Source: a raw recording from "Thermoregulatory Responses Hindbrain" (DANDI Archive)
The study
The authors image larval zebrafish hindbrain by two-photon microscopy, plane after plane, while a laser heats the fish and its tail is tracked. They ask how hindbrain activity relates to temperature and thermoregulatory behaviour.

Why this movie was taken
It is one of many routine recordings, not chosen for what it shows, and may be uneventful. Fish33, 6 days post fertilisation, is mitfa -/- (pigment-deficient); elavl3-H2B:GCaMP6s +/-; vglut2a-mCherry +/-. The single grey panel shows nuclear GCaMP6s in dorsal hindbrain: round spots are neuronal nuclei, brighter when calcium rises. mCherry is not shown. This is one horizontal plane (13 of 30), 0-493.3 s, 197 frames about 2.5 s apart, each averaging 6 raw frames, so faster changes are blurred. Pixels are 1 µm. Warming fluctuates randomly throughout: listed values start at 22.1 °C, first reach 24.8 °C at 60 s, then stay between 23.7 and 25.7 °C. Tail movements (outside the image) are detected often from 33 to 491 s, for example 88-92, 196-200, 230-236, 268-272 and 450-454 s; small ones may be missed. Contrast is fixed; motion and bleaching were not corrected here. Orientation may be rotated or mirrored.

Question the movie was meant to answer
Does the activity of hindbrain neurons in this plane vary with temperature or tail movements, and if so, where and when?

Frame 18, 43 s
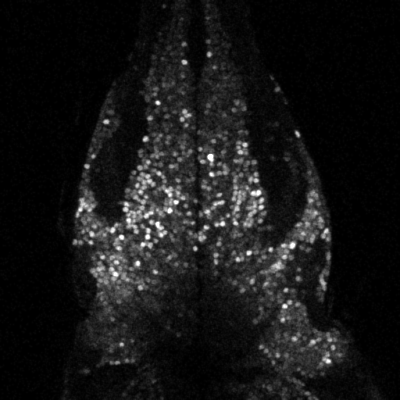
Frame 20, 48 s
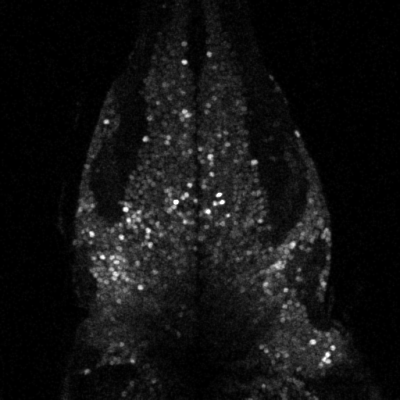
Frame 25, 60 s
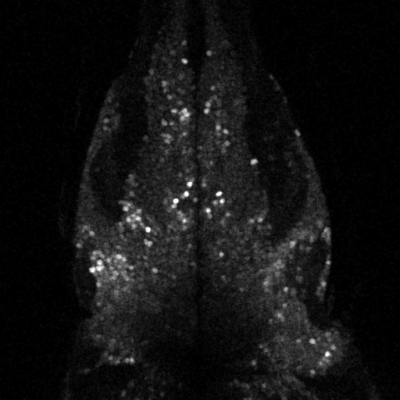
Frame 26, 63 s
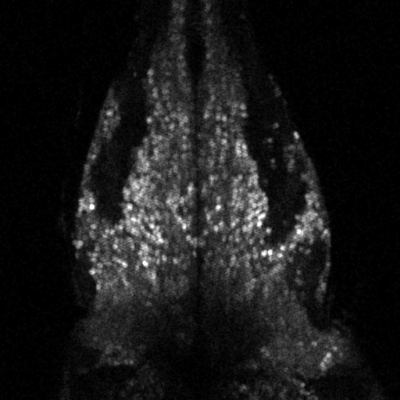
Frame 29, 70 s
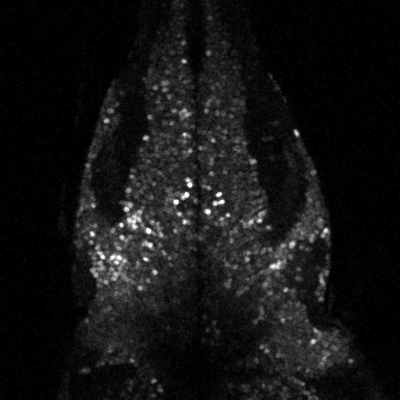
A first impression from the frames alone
A midline group stays active for about 40 s after the first bout, survives the second, and shuts down after the third, one side first. Seen: a sparse chevron of neurons on both sides brightens at 43-50 s as the first burst decays. It is strong at 55 s, still present at 70 and 83 s after the 61-63 s movement, then fades unevenly after the 88-92 s movement and is mostly gone by 113 s. Later returns can be one-sided: the steadier side at 294 s, the opposite side at 423 s. Known: nuclear GCaMP6s decays over seconds, so a plateau of about 40 s needs continued firing, and other larvae have persistent hindbrain circuits for turning and for eye position. Inference: this could be a state that one bout switches on and another switches off, with the two sides first coupled and later separable. Simultaneous bilateral activity is not what an alternating turning circuit usually gives.

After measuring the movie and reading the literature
Midline hindbrain neurons stay on between early bouts
In one zebrafish larva, about a dozen neurons beside the hindbrain midline stayed bright for roughly 20-70 seconds each after its first tail movement and tended to dim on one side before the other; this happened once in one fish while the imaging plane was still settling, and no switching by movement was shown.

No eye video, turn direction, adjacent plane or cell marker was available, so what these cells do is untested, and everything rests on one episode.

After the first tail movement at 33 s most of the medial hindbrain lights up and dims within seconds. As it dims, a chevron of 12 nuclei beside the midline rises, 10 of 12 reaching half height at 38-48 s, counting a brief R1 transient but not L1. Six stay above half height in at least 88% of frames to 88 s; the other six fluctuate. Burst cells elsewhere halve in 2.5 s, so this needs continued firing. Of 12 nuclei in the plane with such a time course, 9 sit in the chevron, though the box was chosen after seeing it.

The first reader's outline holds. The group dips at 61-63 s, partly motion, and recovers. The left tends to end later: median last time above half height 102 s against 88 s (p = 0.006). A stricter rule leaves only one clear laggard, L4, and a quarter-height rule gives p = 0.09. Later returns are weaker and sometimes one-sided.

The sides are neither simply coupled nor simply alternating: 17 of 36 left-right pairs are in phase, 6 in antiphase; dropping bout frames makes it 10 and 12. The antiphase subset was chosen after viewing and does not persist late.

The main threat is depth. The plane settled during the first 115 s, and the episode lies inside that time. One texture test gave 0.50 where unchanged tissue should give 0.84; a wider mask gave 0.60-0.86. Only 13 of 28 always-bright nuclei held steady within 25%, 2 of 6 near the midline. Against this, no reference nucleus rose more than 1.8-fold while the group rose up to 10-fold. Averaging six raw frames cannot create tens of seconds of brightness, but it blurs bouts; the single plane and missing motion correction can shape dips, joins and the last drop.

The switch idea is not supported: of 30 later bouts, 3 were followed by a clear rise on the right and none on the left, and the left offset has no bout. First warming coincides and cannot be separated. None of three other fish showed such a group, at unmatched depths.

The nearest opened paper, PMC5608914, has gaze-linked clusters with prolonged, alternating activity; the published balanced turning state is low on both sides. What is left as new is one bilateral midline plateau. The source paper does not describe it in the passages read. I conclude: probably real persistent activity, cause open.

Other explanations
1. Depth change as whole cause (0.15). Measurements for it: texture around the group differs from the settled plane until about 115 s (0.25-0.75, later 0.9), so the whole episode and the last left drop at 111-116 s fall in that time; one version gave plateau-to-before and plateau-to-late correlations of only 0.50 against 0.84 for before-to-after; of 28 always-bright reference nuclei only 13 stayed within 25% in both epochs, and only 2 of 6 near the midline ((200,196) fell 0.50 to 0.26). Against: wider masking gave before-to-after 0.84-0.86 and plateau-to-either 0.60-0.86; reference nuclei change at most 1.4- to 1.8-fold up while the group rises 2.5- to 10-fold; those references are active neurons too. Depth may well shape single cells and dips.

2. Indicator decay (0.02). Against: 2.5 s half-time elsewhere, and the group rises while the burst falls.

3. Adapting response to first warming (0.1). 23 to 25.7 °C over 30-90 s coincides; temperature stays near 25 °C after the group darkens, late r = 0.33 left and 0.09 right from 10 s samples. Not separable from the first bout.

4. Bout-gated switch (0.08). One onset, right-side offset near one bout; second bout resets nothing, left offset has no bout. Late bout-triggered change: left +0.010 (p = 0.05), right +0.004 (p = 0.36). Larger right rises after bouts at 196, 296 and 412 s are noted but chosen afterwards.

5. Eye convergence or tonic posture (0.15). Could raise both sides; no eye data.

6. Quiet state. Gaps 27-31 s during, mean 12.4 s later; three gaps only.

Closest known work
NEAREST, PMC5608914 (passages opened): hindbrain oscillator; rhombomere 2-3 clusters with prolonged activity after ipsiversive saccades, reorienting about every 12 s. Same: slow left-right modulation in the hindbrain. Left as new: a compact midline group raised on both sides for tens of seconds, seen once.

PMC12803470 (passages opened): turning circuit with left, right and balanced states; balanced state has low mean activity on both sides. Differs: both high here.

PMC4841782 (passages opened): ARTR highly antiphasic, mostly one hemisphere active. Differs likewise.

PMC6936144 (passages opened): abducens codes eye position; putative internuclear neurons medial and dorsal; convergence in prey capture. Could give bilateral activity; no such plateau in the passages read.

PMC10166860 (passages opened): rhombomere 1 heading bump persisting tens of seconds. Same persistence; a moving bump, and rhombomere 1.

PMC8209155 (passages opened): saccade network with convergent saccades; no long plateau in passages read.

PMC10310322 (passages opened): source.

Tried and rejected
Indicator decay: rejected by 162 burst nuclei. Depth alone: unlikely but not excluded. Regular bout triggering: not supported, 3 of 30. Temperature tracking: weak. Whole group as one coupled pair or one alternating pair: both rejected, pairs are mixed. A left-right seed map had no significance test and is not used. Ventral movies were not opened. The paper searches ran out at a check.

